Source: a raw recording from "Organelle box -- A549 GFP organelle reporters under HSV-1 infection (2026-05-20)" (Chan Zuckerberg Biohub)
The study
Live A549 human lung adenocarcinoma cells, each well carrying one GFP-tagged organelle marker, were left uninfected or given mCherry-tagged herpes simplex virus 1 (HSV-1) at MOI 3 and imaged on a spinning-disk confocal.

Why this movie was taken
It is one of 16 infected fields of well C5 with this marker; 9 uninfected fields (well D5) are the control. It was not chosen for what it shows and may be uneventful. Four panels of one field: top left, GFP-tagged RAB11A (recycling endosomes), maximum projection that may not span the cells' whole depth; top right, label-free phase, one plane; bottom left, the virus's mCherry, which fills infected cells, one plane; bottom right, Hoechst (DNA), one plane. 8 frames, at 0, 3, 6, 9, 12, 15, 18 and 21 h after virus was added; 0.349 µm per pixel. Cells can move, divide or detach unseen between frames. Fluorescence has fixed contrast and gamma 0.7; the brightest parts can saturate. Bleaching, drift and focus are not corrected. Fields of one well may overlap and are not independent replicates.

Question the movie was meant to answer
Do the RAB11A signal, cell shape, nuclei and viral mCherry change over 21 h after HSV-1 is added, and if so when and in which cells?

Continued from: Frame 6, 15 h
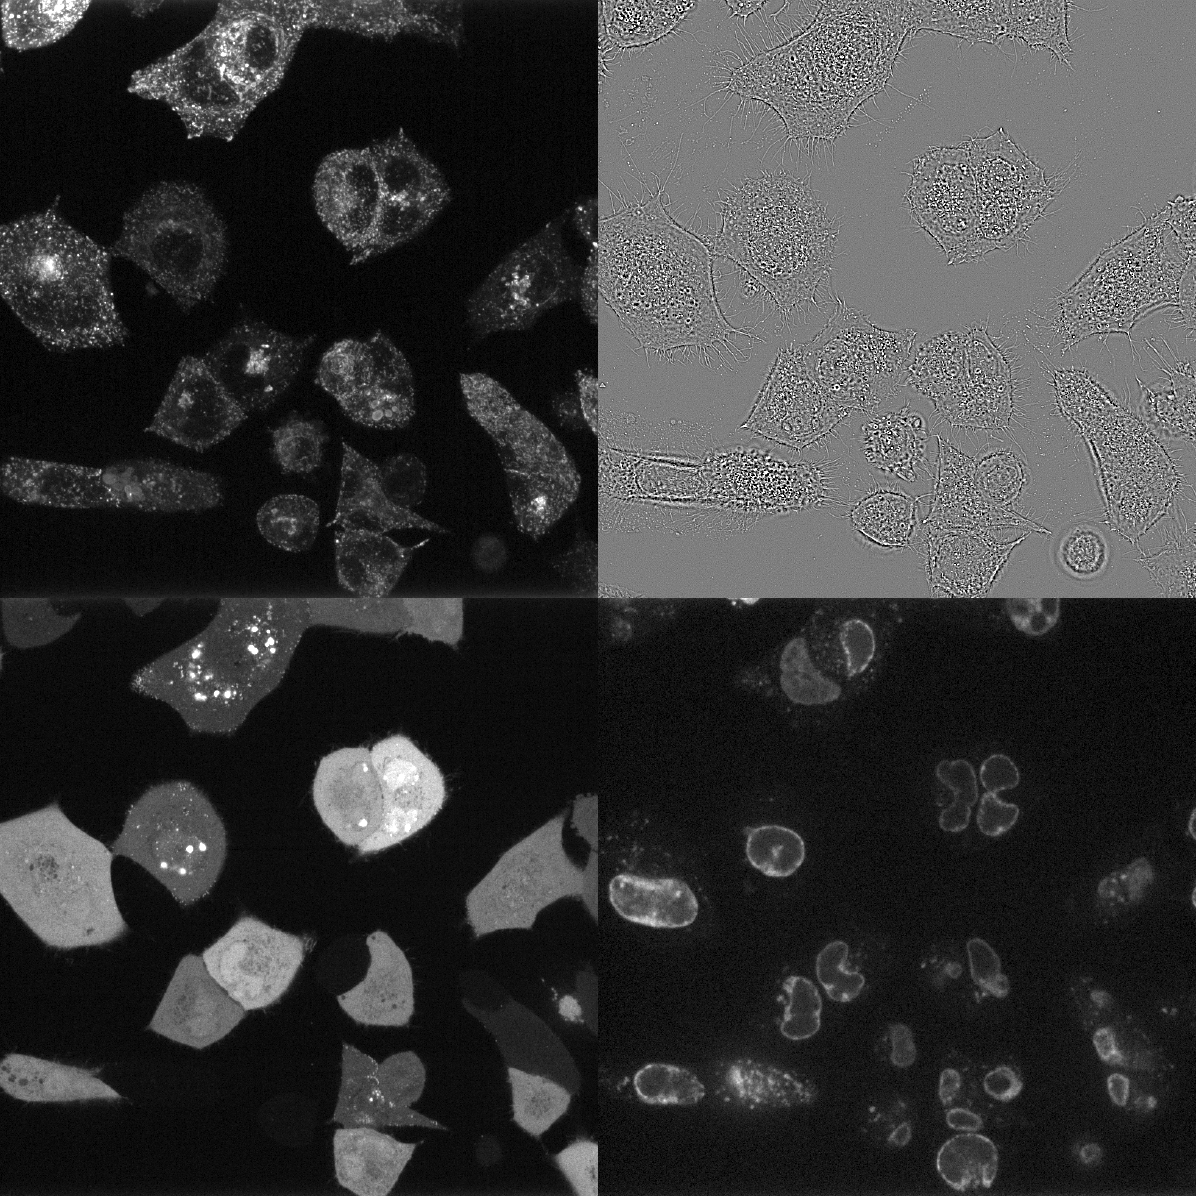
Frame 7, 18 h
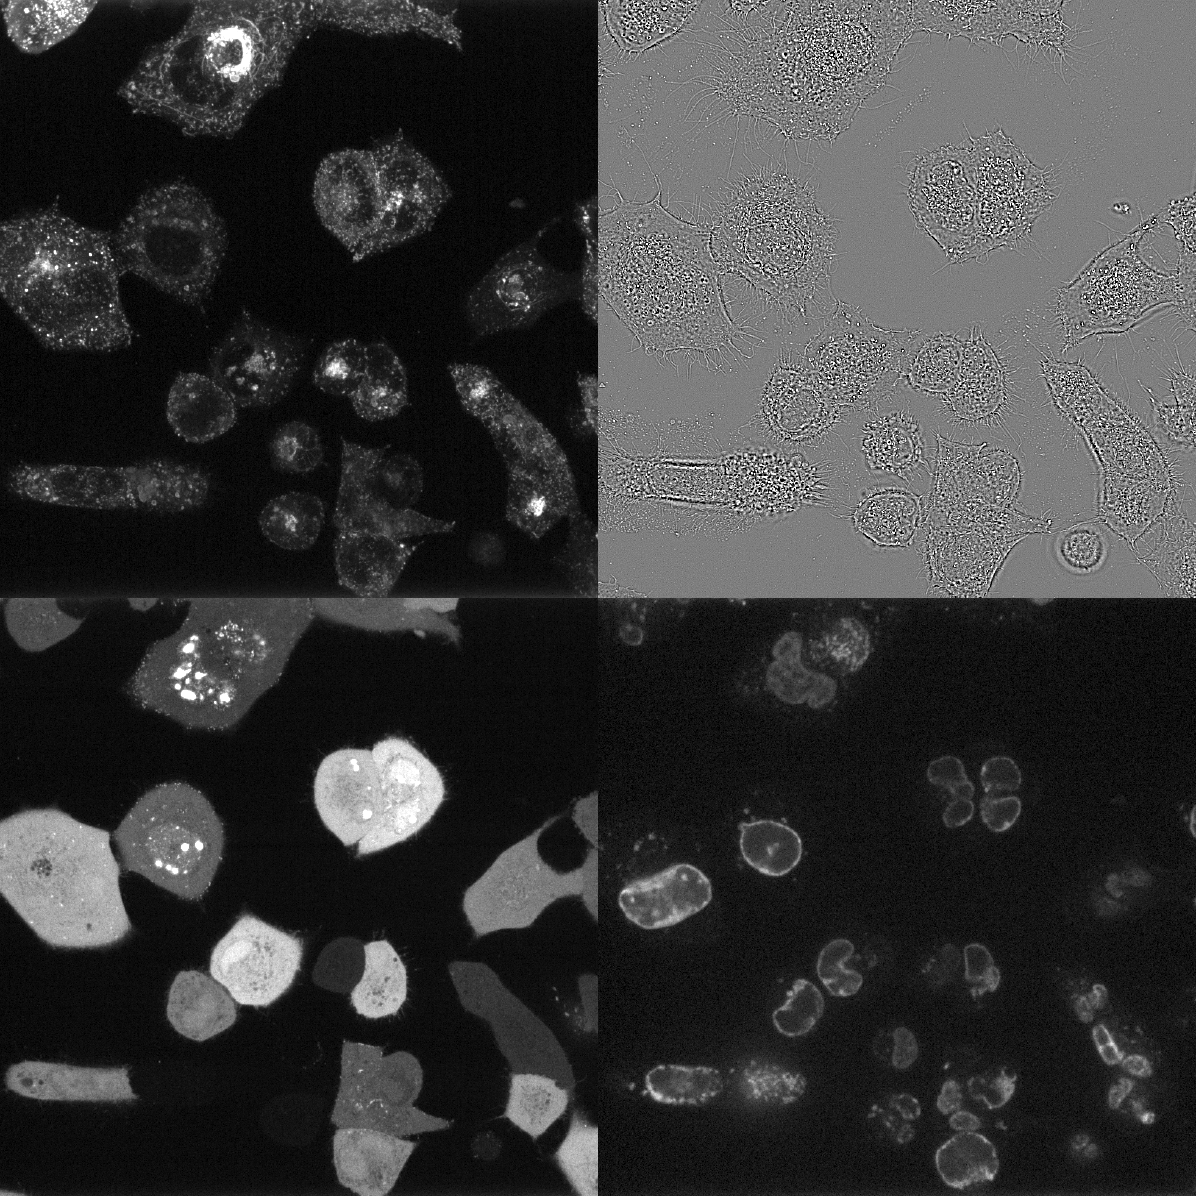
Infected cells are still making viral protein, but their RAB11A compartments are diverging. In the upper cell, RAB11A membranes condense into a dense ring in the cleft between the nuclei, partly overlying one of them, the field's strongest reorganisation so far. In that nucleus the Hoechst rim has become grainy and large mCherry spots have given way to finer specks, while spots over the other nucleus enlarge. Membranes may be gathering where capsids are wrapped, but nuclear breakdown or a focus shift could also explain the nuclear change.

RAB11A foci loosen in the left cell and break into coarse clusters in the right abutting island cell. In HSV-1-infected cells elsewhere, early endosomes gather beside the nucleus and later respread as the assembly compartment fragments (PMC7948757), so loosening may be a later stage rather than recovery. The left cell also gains fine mCherry specks, perhaps particles.

The left abutting cell pulls in and rounds, the crescent-shaped cell shrinks, and mCherry rises in both the latter and the pair's left partner. The crescent's dim neighbour and the far-end cell of the right-hand chain strengthen weakly in mCherry, each with a new bright RAB11A focus. Two small lower-island cells with almost no mCherry also have foci, so compaction does not require strong reporter. The granular cell stays barely above background. The shrunken right-margin cell is now only scattered mCherry fragments and a faint remnant.

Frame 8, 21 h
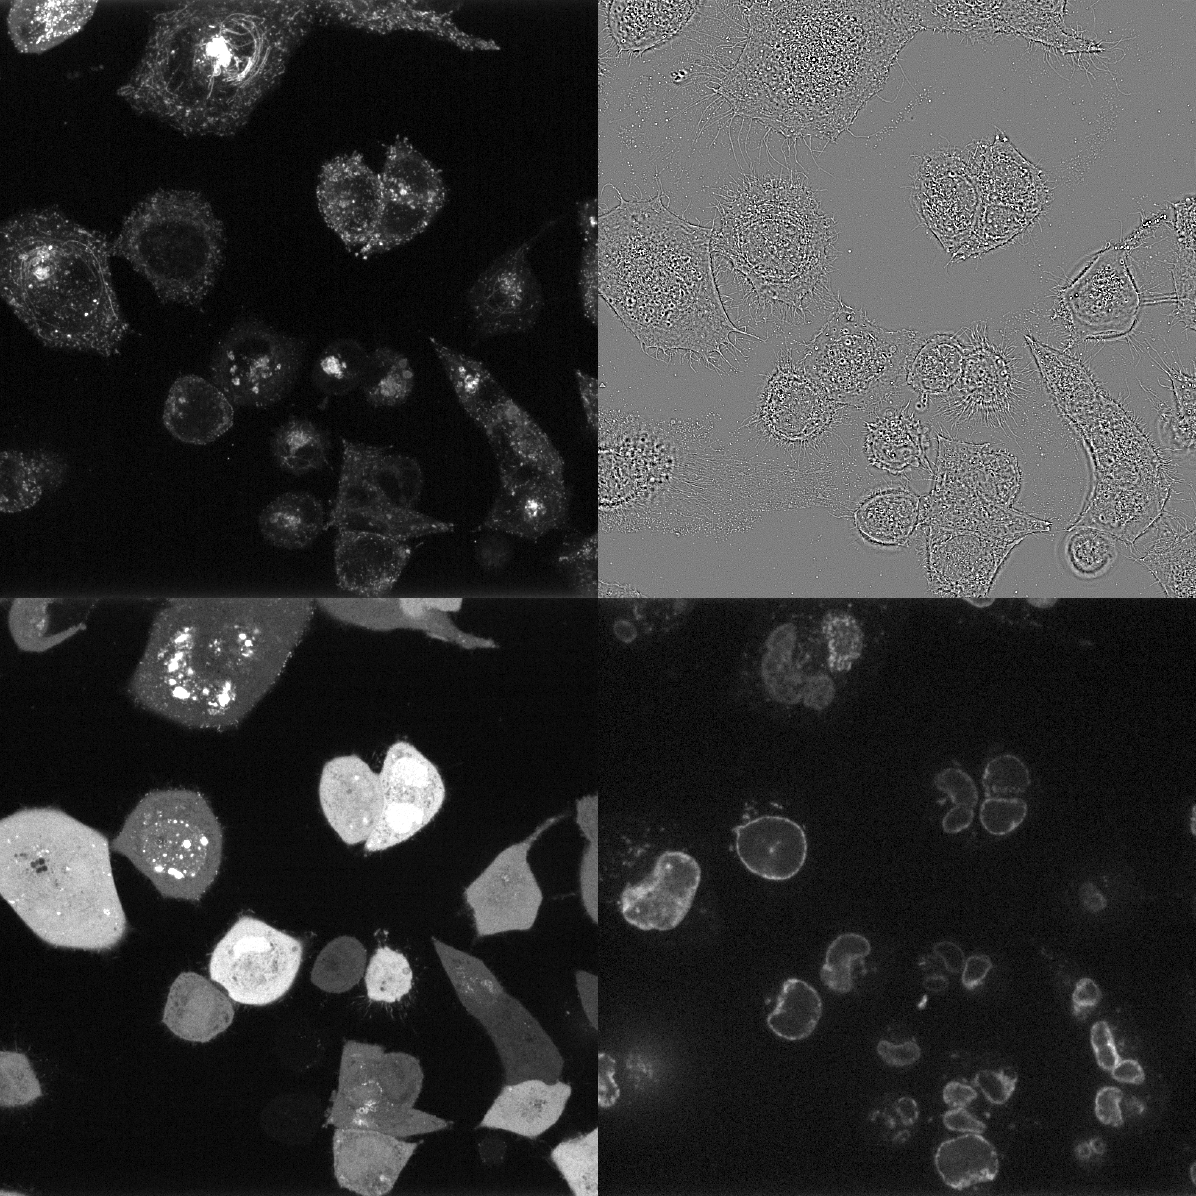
Infected cells are still reorganising RAB11A membranes. In the upper cell the ring resolves into a dense mass between the nuclei, with curved strands sweeping around one; fainter strands appear in the left cell. These are probably recycling tubules drawn along microtubules, perhaps also supplying wrapping membrane. The upper cell's grainy nucleus keeps an outline and regains large mCherry spots, making breakdown less likely than I suggested at 18 h.

mCherry nearly fills both nuclei of the pair's right partner, while the left partner's spots dim, perhaps through focus. In the right-hand chain, the far-end cell overtakes the middle one in mCherry, so they remain separate cells; it shows specks beside its RAB11A cluster, consistent with assembly there but too coarse to prove it.

Adhesion is failing locally: the crescent-shaped cell rounds and parts from its neighbour, and the spread cell that turned on first contracts and detaches from its neighbour, leaving thin tethers. The granular cell withdraws leftward, leaving a fibrous trail, with mCherry still no more than a trace, so retraction doesn't require strong viral expression. Of the shrunken right-margin cell, hardly anything is left. Other positive cells remain spread at 21 h.

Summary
HSV-1 makes its genes and capsids in the nucleus and, as known from other work, wraps capsids in cytoplasmic membranes, with RAB11 among the Rabs required (PMC8262985). RAB11A endosomes, which recycle proteins to the surface, began mostly as scattered puncta in flat, joined cells (0 h). Cells contracted and the island opened by 6 h, cell cover falling from about 64% to 38% of the field, when mCherry was clear in only a minority. Expression then rose unevenly through 21 h. Chromatin moved to the nuclear rim in many cells, suggestively at 6–9 h and clearly by 12 h, probably displaced by replication compartments. mCherry formed large nuclear spots in some cells by 12 h, and fine cytoplasmic specks multiplied by 15 h, perhaps particles in transit. RAB11A gathered into juxtanuclear foci or coarse, ring-like structures from 9–15 h, with new foci still forming at 18 h. By 21 h the upper cell had a dense RAB11A mass with curved strands. Contraction was partly reversible: that cell spread again, while several others rounded late. One early-positive cell at the right margin shrank at 15 h and was almost gone by 21 h, probably dead. Cells therefore followed different courses rather than one synchronous sequence.

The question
This movie answers the question partly. All four features change. Shape changes first (3–6 h), including in cells without visible mCherry. mCherry is faint at 3 h, clear in a few cells at 6 h and widespread by 12 h, with late activation at 15–18 h in the crescent's neighbour and two cells of the right-hand chain; the granular cell never rises beyond a trace. Nuclear rims are clearest at 12–21 h. RAB11A reorganises most visibly at 12–21 h, in the upper, left and island cells, but its form varies and some foci loosen. In three uninfected fields compared with it, cells kept spreading until they covered most of the field and RAB11A stayed mostly punctate, with few dense clumps (0–2 per field at 9–21 h, against a rise from none to nine here). In the two measured for them, nuclei stayed largely unrimmed and mCherry stayed at background. Contraction, rims and RAB11A clumping therefore go with the infected well, though only one control well is available and this does not prove cause cell by cell. Three-hour gaps, focus shifts and changing cell thickness blur timing and intensity.

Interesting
1. The upper and oval cells carry large mCherry spots over nuclei despite modest diffuse signal, while the brighter left cell lacks comparable spots (12–15 h). Cells may differ in viral stage or assembly. The difference is clear, its meaning uncertain. Test with capsid and ICP8 staining, plus electron microscopy of the same cells.

2. The oval cell's nucleus keeps its size to 6 h, then roughly doubles in cross-section, from about 200 to 400 µm² by 18 h, as its interior clears. Replication-compartment growth could expand it; infected Vero nuclei also enlarge by 12 h (PMC6832731). I am fairly sure it enlarges, though one plane could mislead. Test with volumetric imaging and a viral DNA-polymerase inhibitor.

3. RAB11A's mass and curved strands in the upper cell at 21 h lie near large mCherry spots, but no fixed mCherry level predicts compaction: some cells with almost no mCherry have foci. Recycling membranes could be redirected to virus wrapping, or simply gathered by rearranged microtubules. The structure is clear, the function speculative. Test with tubulin and glycoprotein co-imaging, RAB11A depletion with virus titres, and nocodazole.

